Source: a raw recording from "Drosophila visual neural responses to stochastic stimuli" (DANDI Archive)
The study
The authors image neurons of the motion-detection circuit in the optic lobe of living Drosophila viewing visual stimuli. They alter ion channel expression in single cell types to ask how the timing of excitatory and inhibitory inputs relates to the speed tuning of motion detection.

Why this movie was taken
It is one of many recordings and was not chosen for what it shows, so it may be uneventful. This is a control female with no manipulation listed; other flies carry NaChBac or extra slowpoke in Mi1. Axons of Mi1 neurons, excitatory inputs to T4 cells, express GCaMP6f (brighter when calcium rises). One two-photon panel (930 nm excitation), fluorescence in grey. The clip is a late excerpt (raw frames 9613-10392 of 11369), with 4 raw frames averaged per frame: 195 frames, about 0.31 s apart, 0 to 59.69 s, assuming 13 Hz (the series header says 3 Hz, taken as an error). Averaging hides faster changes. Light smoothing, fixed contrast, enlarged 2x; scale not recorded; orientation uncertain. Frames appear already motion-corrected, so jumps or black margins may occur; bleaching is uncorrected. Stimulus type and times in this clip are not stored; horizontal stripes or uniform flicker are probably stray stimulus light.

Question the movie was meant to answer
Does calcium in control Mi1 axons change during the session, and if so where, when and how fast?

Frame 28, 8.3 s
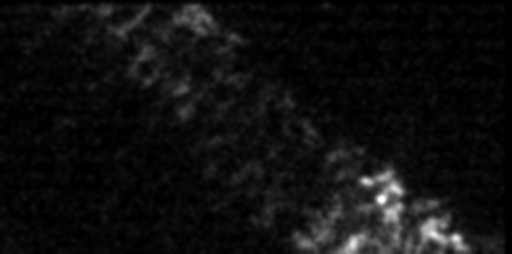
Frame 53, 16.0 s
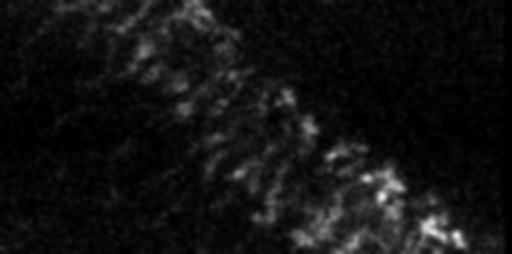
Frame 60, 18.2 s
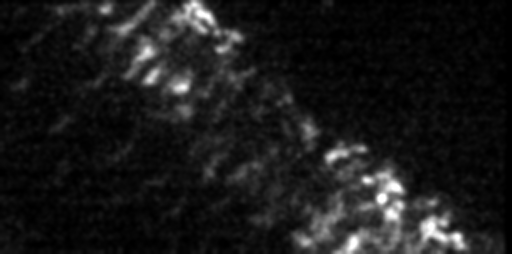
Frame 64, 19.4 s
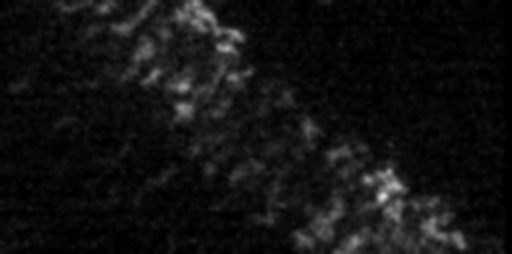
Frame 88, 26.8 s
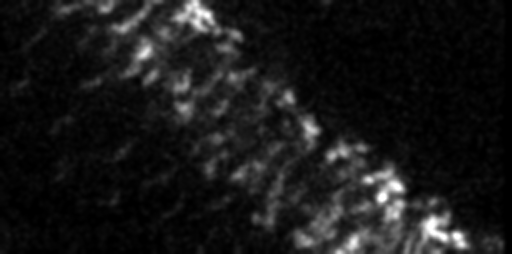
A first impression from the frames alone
Shared surges also recur about every 33 frames, so the fast fluctuations may be a repeated waveform. The notes treat fast shared fluctuations as separate from the 10 s cycle. The broad peaks they report at 6.5, 16.6, 26.8, 36.9, 47.7 and 57.8 s (frames 22, 55, 88, 121, 156, 189) are 33, 33, 33, 35 and 33 frames apart. An earlier shared rebound recurs at about 14.8, 25.2, 35.1, 45 and 55.2 s, and an upper-group flare near 11.1, 20.6, 30.2, 40.0 and 50.5 s. Inference: the fly may be seeing the same stochastic sequence each cycle, so each terminal repeats its own waveform. That would make visually driven calcium more likely than spontaneous movement, and would give repeats for measuring Mi1 timing. Cautions: these peaks were chosen from many, the double surges at the end of each cycle are not equally spaced (36.9/37.5, 46.8/47.7, 56.6/57.8 s), and stimulus-evoked movement would repeat too.

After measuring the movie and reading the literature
Flicker strength, not its sequence, cycles every 10 s
In one fly, fast brightness surges in its visual neurons partly follow flickering light whose strength alternates on a 10-second cycle, and we found no sign that the same flicker or the same fast response is replayed each cycle.

The stimulus log and raw 13 Hz frames, which would decide this question, were not available. What follows rests on a one-minute excerpt averaged over four frames.

Mi1 neurons carry light-increment signals to the T4 motion detectors. The first reader saw strong shared surges about every 33 frames and suggested that the fly was shown the same random sequence every 10 s. Calcium in these axons does cycle every 10 s, and 46% of slow variance repeats. The fast waveform mostly does not. The six listed peaks slide by 1.6 s against the cycle, and the shared fast trace repeats at only 0.09, where 20% frozen variance would give about 0.31; repeated flashes elsewhere give 0.92. Neither the high-flicker nor the low-flicker halves repeat on their own. Against this, a small local component does repeat above chance, and 10% frozen variance is not excluded.

Light leaking into the microscope suggests why. In the main movie, flicker in a tissue-free corner correlates with calcium in 75 of 76 tiles and leads it in 76 of 76, predicting a third of fast shared variance. Its sequence does not repeat (0.002), but its strength is larger in one half of every held-out cycle, 5 of 5. Flicker strength cycles near 10 s in 4 of 6 movies, one of these weakly; two others show no such cycle. The lead of light over calcium is borderline in rec_15982561 and absent in rec_15983339, where added stray light may explain the correlation.

The simplest reading, which is inferred, is random flicker alternating in contrast. Two alternating stimulus types remain possible, since terminals differ in which half is brighter. So the reader was probably right that the surges are visually driven and wrong about the frozen sequence.

Calcium per unit flicker is higher in weak halves in 5 of 5 cycles here, 4 of 5 and 2 of 5 in two NaChBac flies. This resembles contrast adaptation, a known kind of result (PMC7003801, title only), but saturation and circular mask fitting are not excluded. The nearest paper opened, PMC6823504, shows Mi1 under random flicker with other indicators.

Could processing have made this? Four-frame averaging hides most fast flicker, and could hide a frozen sequence faster than 0.3 s; bleed-through of light contributes; display clipping affects 8% of corner pixels in the main movie. Excerpting leaves only six cycles. None of these naturally makes a 10 s alternation of flicker strength. In practice, cycle averaging of this clip should not be relied on for fast Mi1 timing.

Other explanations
1. Frozen sequence replayed each 10 s (first reader). Against: stray-light sequence repeat 0.002, shared calcium 0.091, below what 20% frozen variance gives. For: weak local repeat and about 10% frozen variance not excluded. Likelihood 0.07 as the main account.
2. Two alternating stimulus types, for example full-field flicker and a spatial pattern. For: tiles differ in which half is brighter (5th to 95th percentile -0.53 to +1.10), and local residuals repeat. Against: light-calcium correlation equal in both halves (0.51, 0.52). Cannot be settled without the log. Likelihood 0.25.
3. Movement or focus. For: slow vertical shift repeats near 32.4 frames (r 0.33). Against: weak fast correlation, and the lead by stray light. Likelihood as main cause 0.04.
4. Stray light simply added to tissue. For: slope about 1 and no lag in rec_15983339, so there it may explain the correlation. Against in the main movie: slope 4.7 to 12 and a lag. Likelihood in main movie 0.04.
5. Spontaneous activity. Against: would not follow stray light. May contribute to the unexplained two-thirds. Likelihood as main cause 0.05.

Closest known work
Nearest paper opened: PMC6823504 (Mano et al. 2019, same group). Mi1 voltage and glutamate imaged at about 13 Hz under full-field random binary stimuli at 120 or 60 Hz. Same: Mi1 under random flicker. Differs: not calcium; no 10 s amplitude cycle in the passages read. What is left beyond it: only the 10 s alternation of flicker strength in these files, which is probably stimulus design, not biology.
PMC13211874 (C2/C3 feedback; passages): Mi1 GCaMP6f axons, ternary noise bars for 500 s. No contrast alternation in the passages read.
PMC11450186 (passages): states contrast gain in Tm2 and Tm4, citing Matulis 2020 and Drews 2020; not Mi1.
PMC7003801 (Matulis et al. 2020, Heterogeneous temporal contrast adaptation in Drosophila direction-selective circuits): tried, not openable, title from a reference list. By title probably the closest; recalled use of switched contrast is a lead, not a test.

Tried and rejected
Phase-randomised surrogates: rejected because they keep the autocorrelation; replaced by circular shifts of cycles. Period scan: 43 frames competes with 32.3 for the shared fast trace. Background waveform at 32.1-32.6: at most 0.10. Row-stripe variance as a contrast readout: no significant cycle, a failed prediction of the contrast reading, perhaps because stripes average over 4 frames. After stray light is regressed out, best fast period in the main movie is 43.2, but in rec_15982561 it stays at 32.4 (0.131), so a cycle-locked part there is not explained by stray light. Contrast adaptation against saturation: undecided.

